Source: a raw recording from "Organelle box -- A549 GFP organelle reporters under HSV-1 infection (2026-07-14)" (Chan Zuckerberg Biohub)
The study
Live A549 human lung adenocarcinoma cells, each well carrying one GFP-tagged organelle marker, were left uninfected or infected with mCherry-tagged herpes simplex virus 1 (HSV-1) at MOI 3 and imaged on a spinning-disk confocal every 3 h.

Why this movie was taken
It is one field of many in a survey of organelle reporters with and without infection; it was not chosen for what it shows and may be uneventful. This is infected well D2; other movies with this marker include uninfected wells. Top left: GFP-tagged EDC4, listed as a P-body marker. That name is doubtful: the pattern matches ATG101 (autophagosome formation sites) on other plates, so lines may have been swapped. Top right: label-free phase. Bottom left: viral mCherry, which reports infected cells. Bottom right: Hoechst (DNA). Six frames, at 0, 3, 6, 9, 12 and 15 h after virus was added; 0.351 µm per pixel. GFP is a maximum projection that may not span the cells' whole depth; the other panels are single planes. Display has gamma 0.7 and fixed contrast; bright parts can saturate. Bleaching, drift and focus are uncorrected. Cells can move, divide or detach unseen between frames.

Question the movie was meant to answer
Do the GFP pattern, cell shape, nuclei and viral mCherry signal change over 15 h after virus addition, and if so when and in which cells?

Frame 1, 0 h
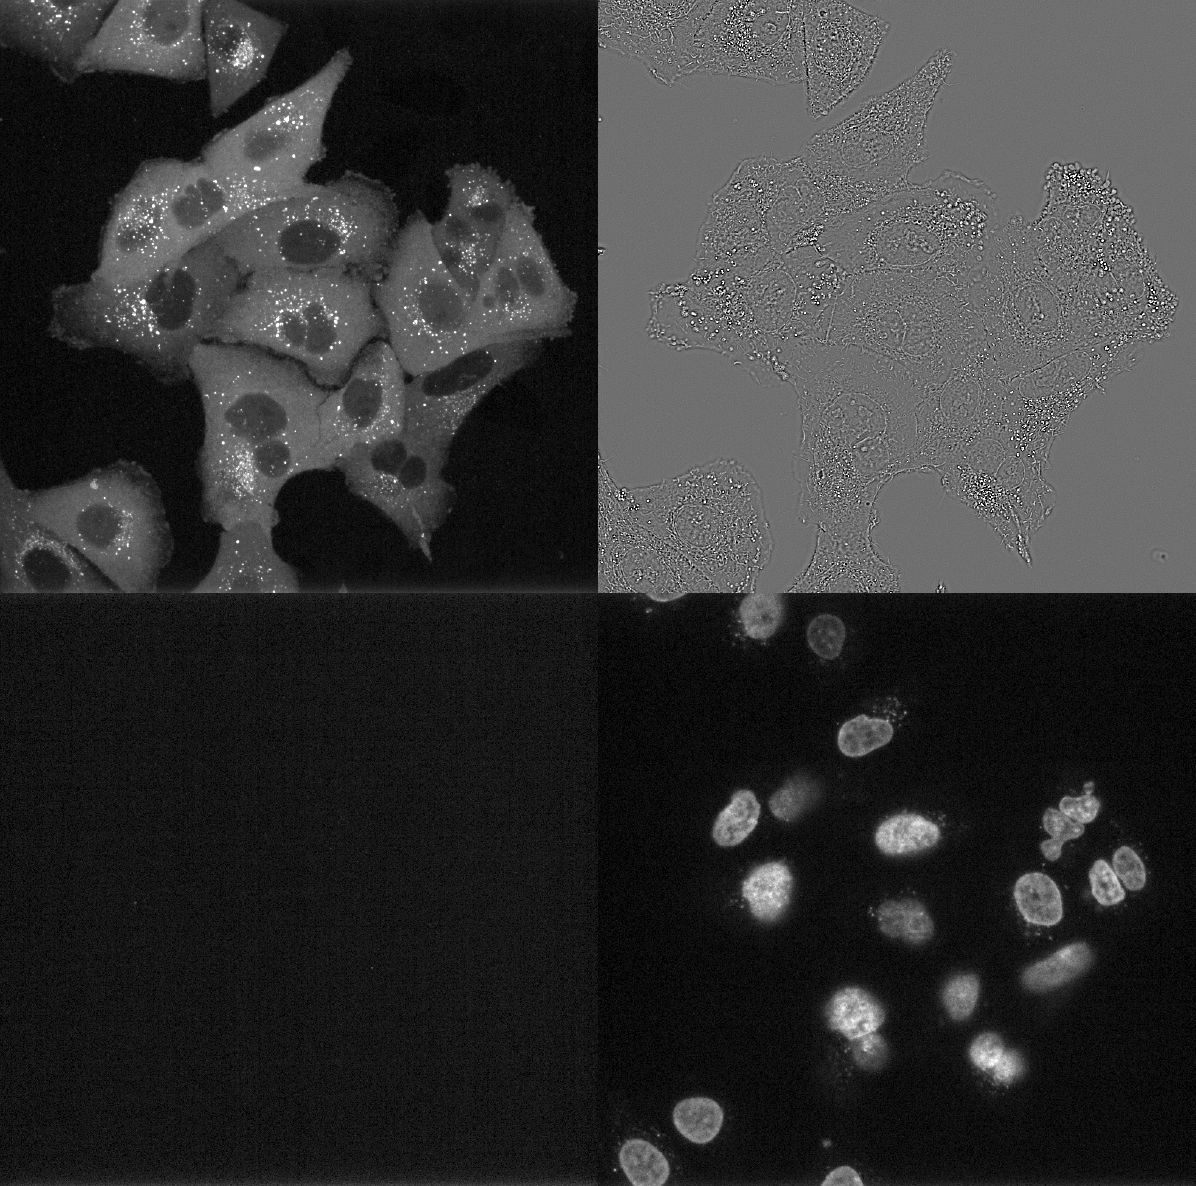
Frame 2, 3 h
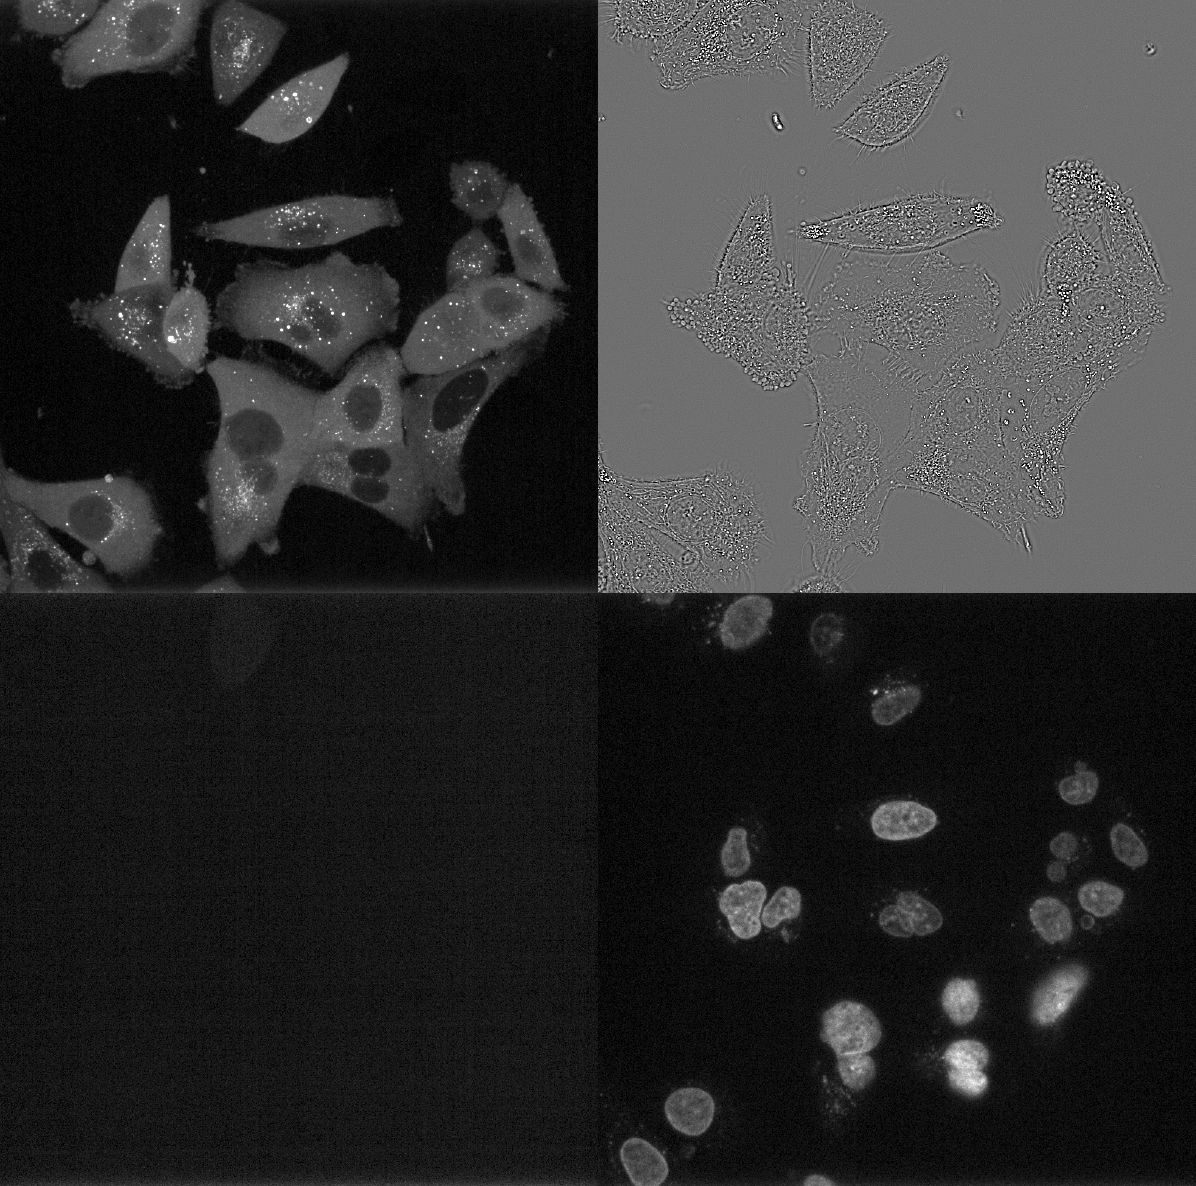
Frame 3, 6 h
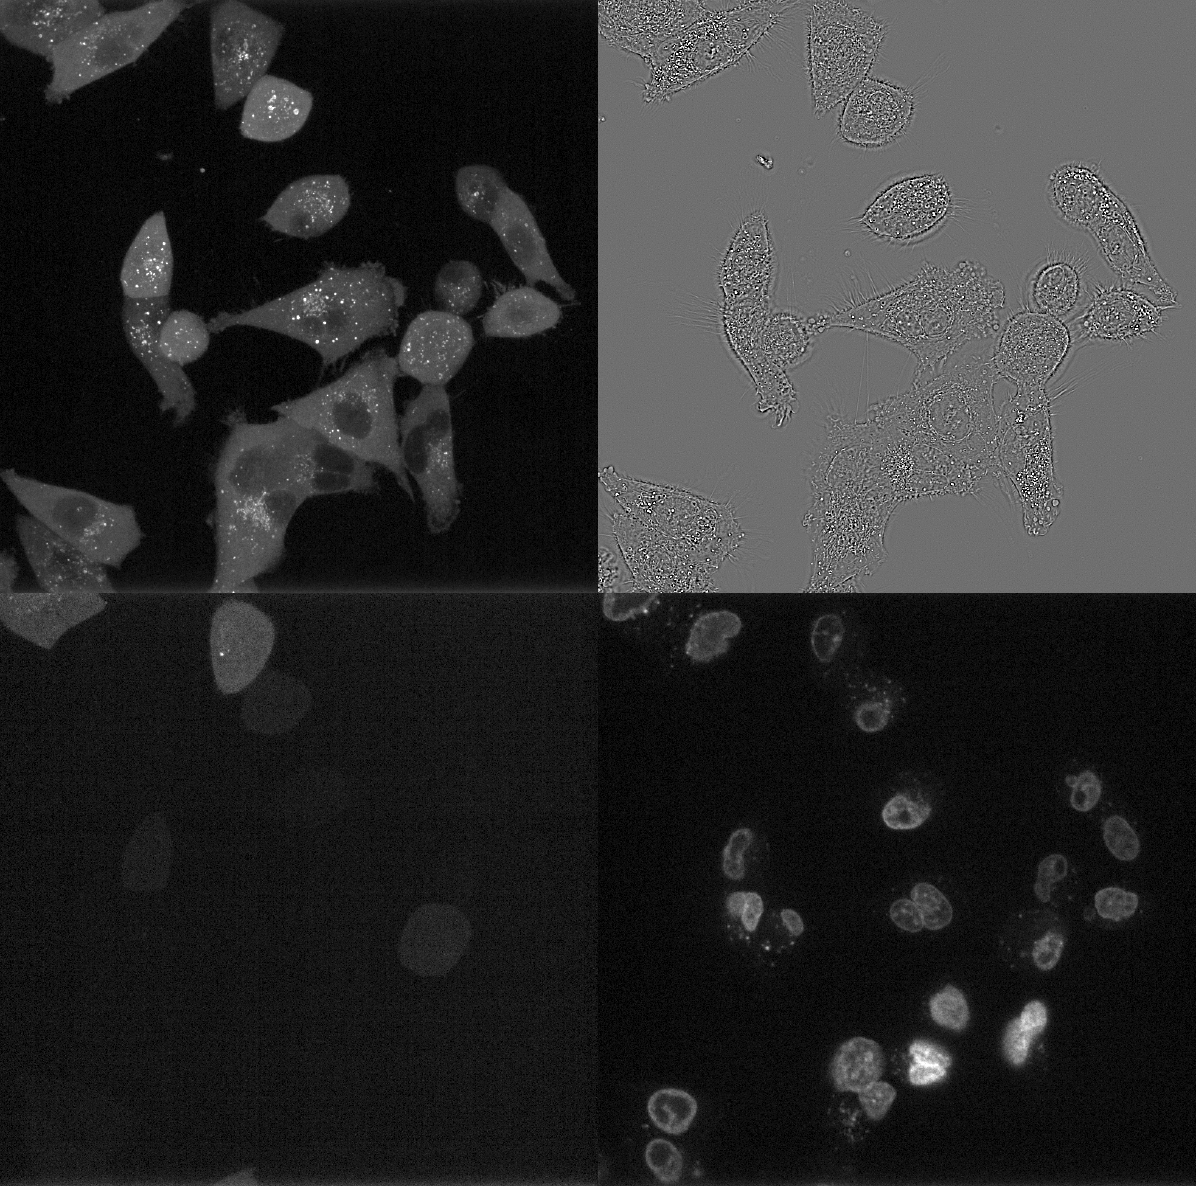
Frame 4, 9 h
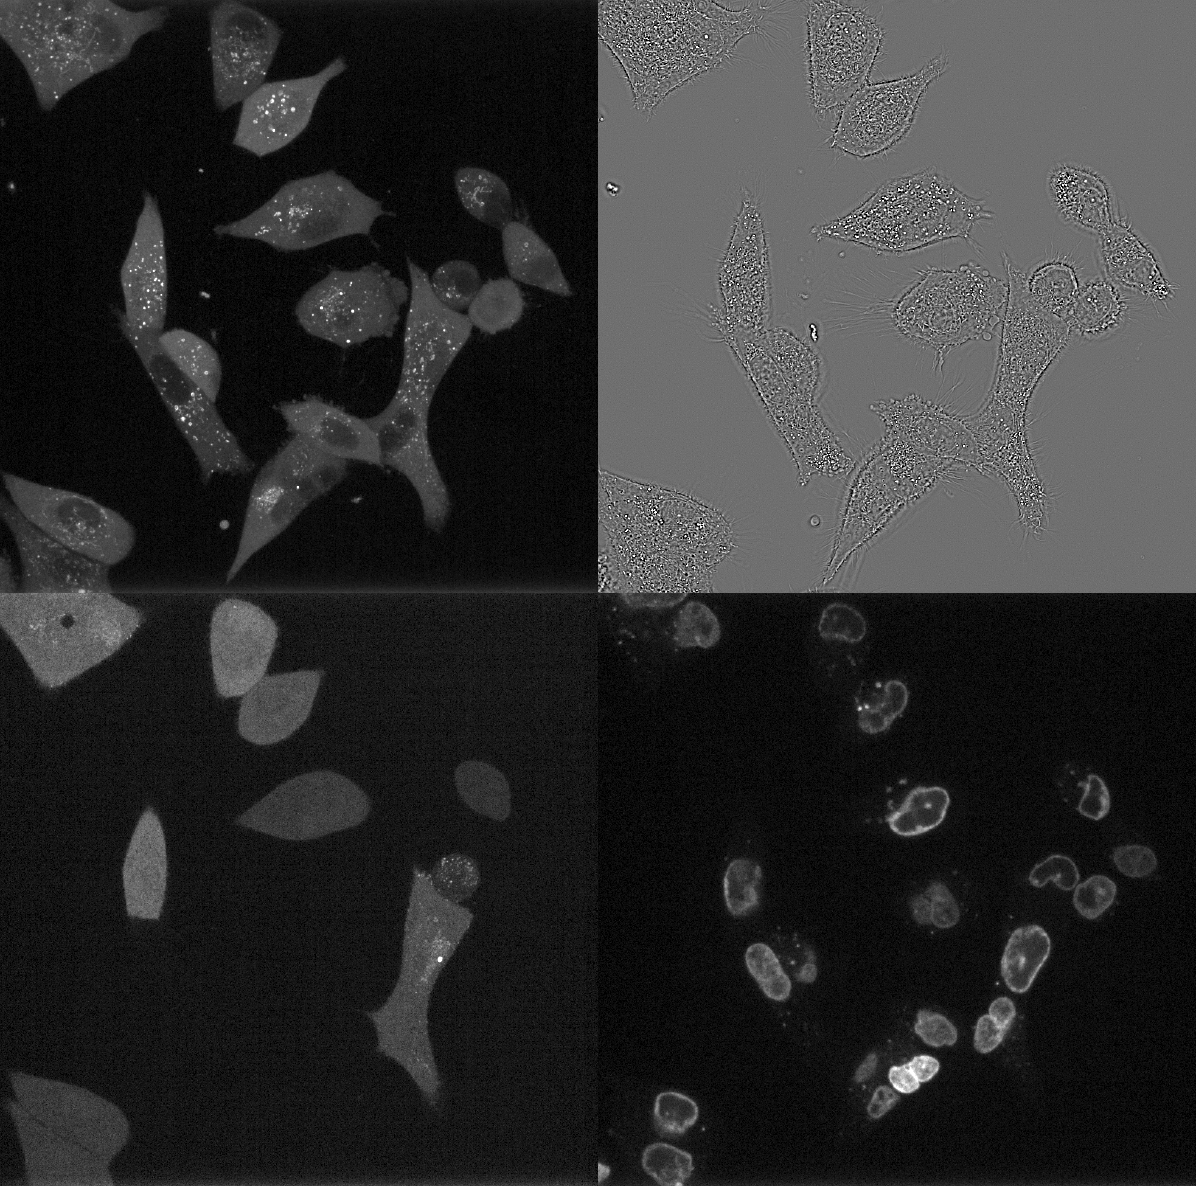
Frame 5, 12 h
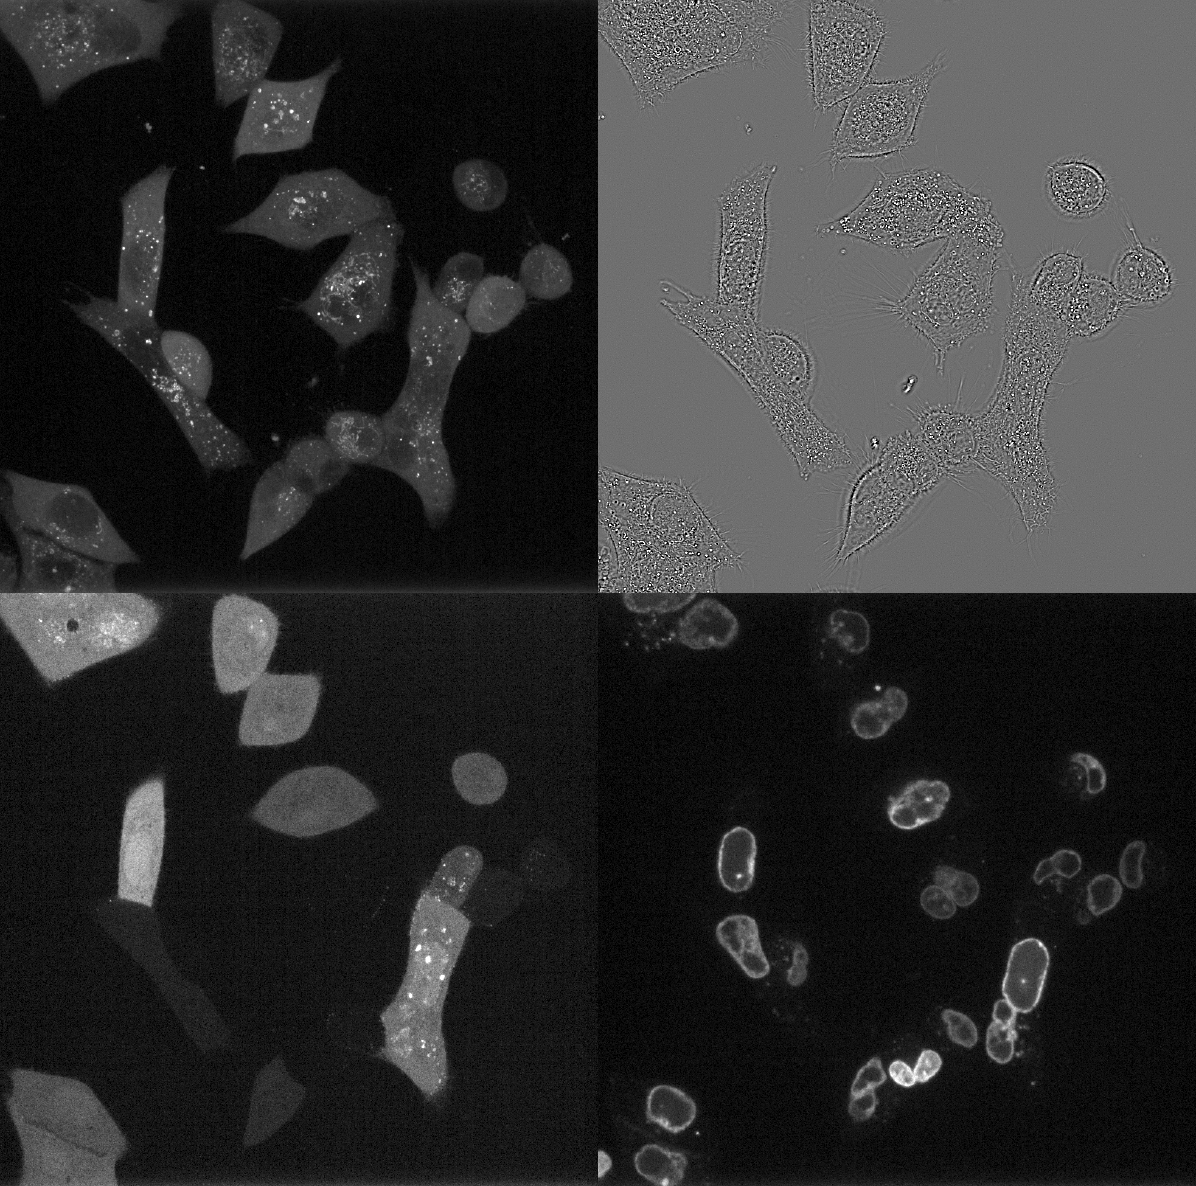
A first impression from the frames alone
Infected cell merges with a dark neighbour between 6 and 9 h, mixing both viral mCherry and host GFP. Seen: at 6 h mCherry stops sharply at the cell border and diffuse GFP steps the opposite way. At 9 h both steps are gone and mCherry fills the joint outline around two nuclei. Two opposing cytoplasmic tracers equalising together is hard to explain by new infection of the neighbour. Inference: virus-induced fusion within 9 h in a field where most touching pairs keep their borders, so it is selective or syncytium-prone. The event itself fell between frames.

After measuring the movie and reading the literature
Herpes-infected lung cells merge with neighbours by 9 hours
In herpes-infected lung cancer cells, 3 of 14 hand-picked touching pairs appeared to merge into one cell between 6 and 9 hours; in the clearest one a red viral protein and the cell's own green protein both evened out and the nuclei met, but that the virus caused it was not tested.

What cannot be settled comes first. These movies have no membrane label, no frames between 6 and 9 h, no block of viral fusion proteins and no stock sequence. Merging is therefore inferred from two tracers, border lines and nuclei, and a viral cause is inferred from known biology.

The reader's observation holds. At 6 h a cell filled with viral mCherry abuts a dark, GFP-brighter neighbour: mCherry drops from 116 to 8 as GFP climbs from about 150 to over 207. By 9 h mCherry is about 210-247 and 221-232 on the two sides, its largest local step falling from 2.99 to 0.19 log2 units. The GFP ratio moves from 0.71 to 0.85-0.97, mostly because the bright side loses signal faster than the field fades. The phase border disappears, and nuclei that were 18.9 µm apart at 0 h touch from 9 h on. Fusion is the best reading. One measure resists it: the largest local GFP step barely shrank (0.38 to 0.33), because the merged cytoplasm is uneven.

Neither tracer suffices alone. In the same field, pair e reached equal mCherry (100 vs 97) with its GFP step intact, and pair d lost most of its GFP step while mCherry stayed at 66 vs 0. In C2 a pair looked merged in mCherry at 15 h and showed its border again at 18 h. The reader's stress on two opposing tracers was sound; mCherry filling the neighbour would not have been enough.

It recurs. Of 14 hand-picked touching pairs in two D2 fields, 3 read as merged by 9 h: this one, a clear one in field D2_6, and a second in the main movie that is probable, since its far end was still dimmer at 9 h and levelled by 12 h. C2 adds one probable event. None of 10 uninfected pairs merged, but 3 of 14 against 0 of 10 could be chance (p about 0.18), and pairs were not chosen blind.

Could processing do it? GFP is a maximum projection, which can hide overlap; the mCherry and Hoechst planes could miss a slanted border. Neither readily explains even single-plane mCherry in three successive frames together with nuclear contact. Fixed scaling and bleaching do not explain it, since neighbouring pairs keep their steps.

The dark neighbour was probably infected already at MOI 3, so this does not show spread to an uninfected cell. Why only some pairs merge is unexplained.

No paper accompanies the record and the strain is unnamed. The nearest paper opened, PMC5962101, calls fusion rare in HSV-1 unless drug-treated or syncytial. What remains new is small: the same kind of event, seen live in A549 cells by 9 h. Practically, single-cell counts after 6 h in this dataset need a fusion check.

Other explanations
1. Independent infection of the neighbour plus chance GFP change (about 0.06). For: each tracer alone misled here. Pair e reached mCherry 100 vs 97 at 9 h with its GFP step intact (0.85 log2). Pair d lost most of its GFP step (0.69 to 0.14) with mCherry still 66 vs 0. Another cell rose from 16 to 236 in mCherry in 3 h. A C2 pair looked merged in mCherry at 15 h, but its GFP border stayed and the mCherry step was back at 18 h. Against: both tracers, the border lines and nuclear contact change together and persist.
2. Overlap or loss of contrast hiding a border (about 0.04). Against: mCherry is single-plane and even across the outline for three frames. GFP is a maximum projection, so overlap could hide the dimmer cell in GFP alone.
3. The neighbour left through the frame edge (about 0.02). Against: its nucleus can be followed.
4. Fusion or cytokinesis failure unrelated to virus (below 0.05; it bears on cause, not merging). Uninfected cells are often binucleate, but no merge was measured in 10 pairs.
5. Bleaching or scaling: rejected, as other pairs keep steps.

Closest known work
Nearest: PMC5962101 (opened, passages). Same: HSV-1-infected cells fusing with neighbours; it says fusion is rare in HSV-1 infections unless cells are salubrinal-treated or the virus carries gB, gK, UL20 or UL24 changes, and reports 20% fusion at 12 h for a gBsyn virus. Differs: mainly Vero cells, fixed, ZO-1/DAPI scoring. What is left as new: only the live A549 setting, two-tracer mixing and the 6-9 h interval.
PMC12499918 (opened, passages). Same: syncytial HSV-1 variants arise readily in Vero passage, a possible origin of a fusing stock. Differs: hypermutator virus, plaque assays.
PMC10892784 (opened, passages). Same: hyperfusogenic ANG gB drives cell-cell fusion. Differs: strain and assay.
PMC13556964 (review, opened, passages). Same: HSV-1 syncytium mechanisms. Differs: no single-cell timing in the passages read.
PMC5676043 (opened, passages). Same: live HSV-1 infection of cells with tagged host proteins. Differs: no fusion in the passages returned.

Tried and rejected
- An automatic internal-step score fell from 4.17 to 0.50 in the top-left pair but gave only 0.37-0.67 for plainly bordered pairs; it failed its positive control and is unused.
- Straight profiles for the second main-movie event, pair e and part of the D2_6 event left the cell or crossed background, so their maximum-step values are unusable. A bent path for the second event at 9 h still crosses a dark dip, so its maximum step (mCherry 1.11, GFP 1.9) is not interpretable either; the same script failed before reaching 12 h and pair e.
- A GFP step lost or kept is not a clean classifier: uninfected pairs u3 and u7 fell from 1.04 to 0.60 and 1.15 to 0.62 without merging.
- A C2 merge in mCherry at 12-15 h was rejected as a look-alike.
- The C2 6-9 h merge is only probable: GFP began nearly equal (0.90) and was 0.84 after.
- The two C2 movies are overlapping views, counted once.
- Pairs were chosen by eye and not blind, so 3 of 14 is not a rate.

